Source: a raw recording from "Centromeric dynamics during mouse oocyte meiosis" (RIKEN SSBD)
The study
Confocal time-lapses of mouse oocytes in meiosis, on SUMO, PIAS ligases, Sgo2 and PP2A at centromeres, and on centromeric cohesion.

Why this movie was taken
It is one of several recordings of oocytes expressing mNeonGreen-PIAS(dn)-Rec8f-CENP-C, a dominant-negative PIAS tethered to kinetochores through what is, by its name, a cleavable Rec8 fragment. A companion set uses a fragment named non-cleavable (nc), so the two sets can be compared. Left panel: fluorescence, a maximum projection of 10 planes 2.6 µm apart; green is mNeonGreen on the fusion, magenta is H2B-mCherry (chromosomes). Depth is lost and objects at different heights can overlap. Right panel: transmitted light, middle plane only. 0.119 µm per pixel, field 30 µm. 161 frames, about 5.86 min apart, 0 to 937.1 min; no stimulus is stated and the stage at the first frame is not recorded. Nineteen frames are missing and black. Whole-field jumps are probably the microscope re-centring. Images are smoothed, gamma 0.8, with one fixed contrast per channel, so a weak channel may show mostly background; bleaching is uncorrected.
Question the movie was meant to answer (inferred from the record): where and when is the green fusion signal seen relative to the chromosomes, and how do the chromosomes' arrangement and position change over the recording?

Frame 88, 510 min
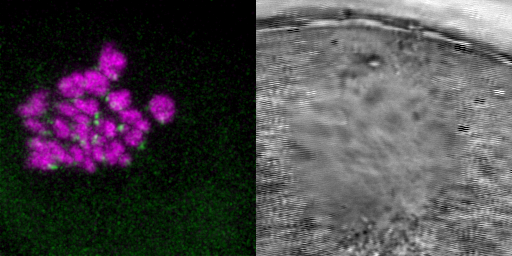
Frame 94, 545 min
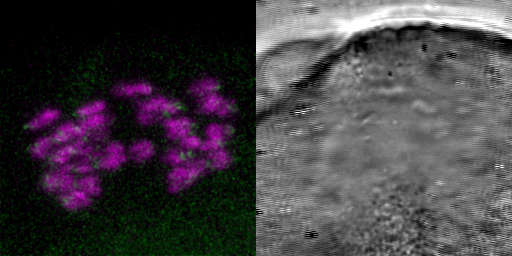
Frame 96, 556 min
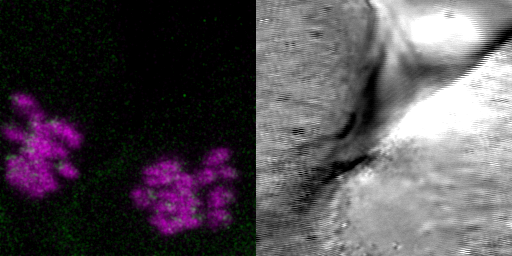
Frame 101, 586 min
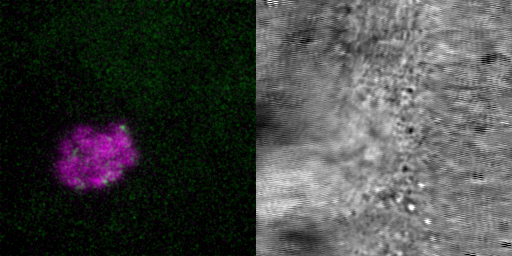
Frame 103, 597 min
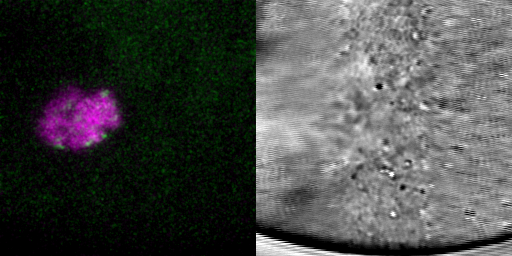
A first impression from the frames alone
Fusion foci fall by about half around anaphase I, but a residue stays at some centromeres for over an hour. Seen: mNeonGreen-PIAS(dn) foci on stretched bivalents at 533 min drop to sparse weak foci by 586 min. H2B-mCherry is nearly back to its metaphase level by then, and some foci are still discrete at 615 min. Notes: non-cleavable oocytes do not lose foci relative to H2B at this stage. Inference: separase cuts only part of the tethered Rec8 linker. One untested explanation is that Sgo2-PP2A at centromeres keeps some of the Rec8 fragment dephosphorylated and protected, so the kinetochore-held linker would act as a local sensor of protection. Incomplete separase access, or rebinding of uncleaved fusion, would look similar.

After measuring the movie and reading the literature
Green foci survive anaphase I without halving per chromosome
In one mouse egg cell whose centromeres carry a green protein on a linker named as cuttable, the spots dim when chromosome pairs separate, but green per amount of DNA signal does not halve; it then rises while the chromosomes are clumped and drops again, as it also does in two cells with the uncuttable linker.

Untested first: no movie here perturbs separase, Sgo2 or PP2A, and only projections exist, so cleavage and protection cannot be shown.

When homologues part at meiosis I, separase cuts Rec8 on the arms while centromeric Rec8 is shielded. A fusion hanging mNeonGreen-PIAS(dn) on CENP-C through a Rec8 fragment should lose its green if the linker is cut. The first reader saw foci halve at anaphase I, leaving a residue.

In L40 the raw drop is there: brightest pixels go from 101 at 533 min to 45-63 at most frames over the next 40 min, visibly dimmer. But H2B dims too (median 112 to 66-85), and from frame 98 one of two chromosome sets is in view. Green per H2B goes from 0.117 to about 0.09-0.11 (0.072 in one frame cut by the edge). Against metaphase it is 1.05, then 0.96; the punctate part falls 20-30%. Green per H2B then climbs to 0.168 in the clump and falls after 615 min to 0.03-0.06.

That climb and fall occurs in 4 of 4 oocytes that stay in view, including 2 of 2 non-cleavable. A linker that cannot be cut does not report cutting, so tether binding or compaction is likelier (inference). Net green is nil before nuclear envelope breakdown, so it is not bleed-through.

A smaller difference may be real. In the first three separated frames, 3 of 3 cleavable oocytes (1.05, 1.09, 0.79) lie below 3 of 3 non-cleavable (1.75, 1.48, 1.32), for every mask and baseline tried. Against it: the first separated frame overlaps in 8 of 9 choices, punctate signal overlaps with a short baseline, and later L47 exceeds L13 non-cleavable. L9 alone is far higher than L13, so oocyte spread matches the effect. Partial cleavage is about an even bet.

Projection could produce part of this: overlap in a clump adds foci together, and depth dims green and red differently. The ratio to H2B guards only partly.

The closest work opened, PMC8629431, finds that SGOL2 delays cleavage of kinetochore-proximal REC8 until late telophase I, so delayed loss would be expected biology. A Rec8 separase sensor with this readout exists (PMC12017502). I did not find the source paper and the record has no text; its Fig. 4A-C probably makes this comparison.

Verdict: dimming confirmed in one movie, halving per chromosome not; partial cleavage possible; protection untested. Low interest.

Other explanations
Not mutually exclusive. 
1. Depth, motion blur, edge and counting one set explain the whole fall in L40, no cleavage (about 0.4). For: median red falls to 0.6-0.8; L25 nc focus contrast also drops (28 to 18-21) and L9 nc from 38 to 14-19. Against: nc green/H2B rises at the same stage. 
2. Sgo2-PP2A protects a fraction of the linker (about 0.1). For: SGOL2 delays cleavage of endogenous centromeric REC8 to late telophase I (PMC8629431). Against: nc oocytes show the post-clump fall too; no test of protection. 
3. Poor substrate or incomplete separase access (about 0.25); cannot be told from 2 here. 
4. Loading of uncut fusion from cytoplasm (about 0.4 as contributor). For: green rises f98-f103. Against as sole cause: the rise reverses within about 40 min. 
5. Difference in tether amount or oocyte state between constructs rather than cleavage (about 0.3): L9 nc alone is far higher than L13 nc, so between-oocyte spread is as large as the effect. 
6. Remaining foci are noise (under 0.05): they exceed the surrounding-noise threshold and recur. 
7. Bleaching as cause of the step: unlikely, a rise follows.

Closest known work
Nearest: PMC8629431 (opened, passages): endogenous centromeric REC8 in mouse oocytes is protected by SGOL2 at anaphase I but cut by late telophase I; pericentromeric REC8 survives to MII. Same: Rec8 near kinetochores outlasting anaphase I. Differs: endogenous cohesin, super-resolution fixed imaging, Sgol2 and separase mutants; here an artificial CENP-C fusion without perturbation, and nc shares the late fall. Left as new: only the behaviour of this fusion, possibly in the unread source paper. 
PMC12017502 (opened, passages): H2B-mScarlet-hRec8-mNeonGreen sensor in mouse oocytes, green/red ratio on DNA at anaphase I. Same readout; chromatin-wide, no PIAS. 
PMC12436617 (opened, passages): chromosome-localised Scc1 sensor, with and without separase. 
PMC9656630 (opened, passages): review; Rec8 sensor cleavage needs S482 phosphorylation by Aurora B/C. 
PMC8013787, PMC5612927 (not opened, abstracts): centromeric Rec8 protection.

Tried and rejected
Rejected: recovered H2B brightness as proof of green loss (median recovers, total does not, since one set has left). Rejected: H2B bleed-through. Not supported: foci at only some centromeres; counts are near the 20 dyads expected, but two detectors disagree in crowded clumps. My first alignment dropped the first separated frame in some movies and not in others; redone with one rule in a check, which weakened the contrast (first frame overlaps). Not run: raw z-stack tracking (no stacks), perturbations, blot. L30 and mut_L27 not opened (limit of five).

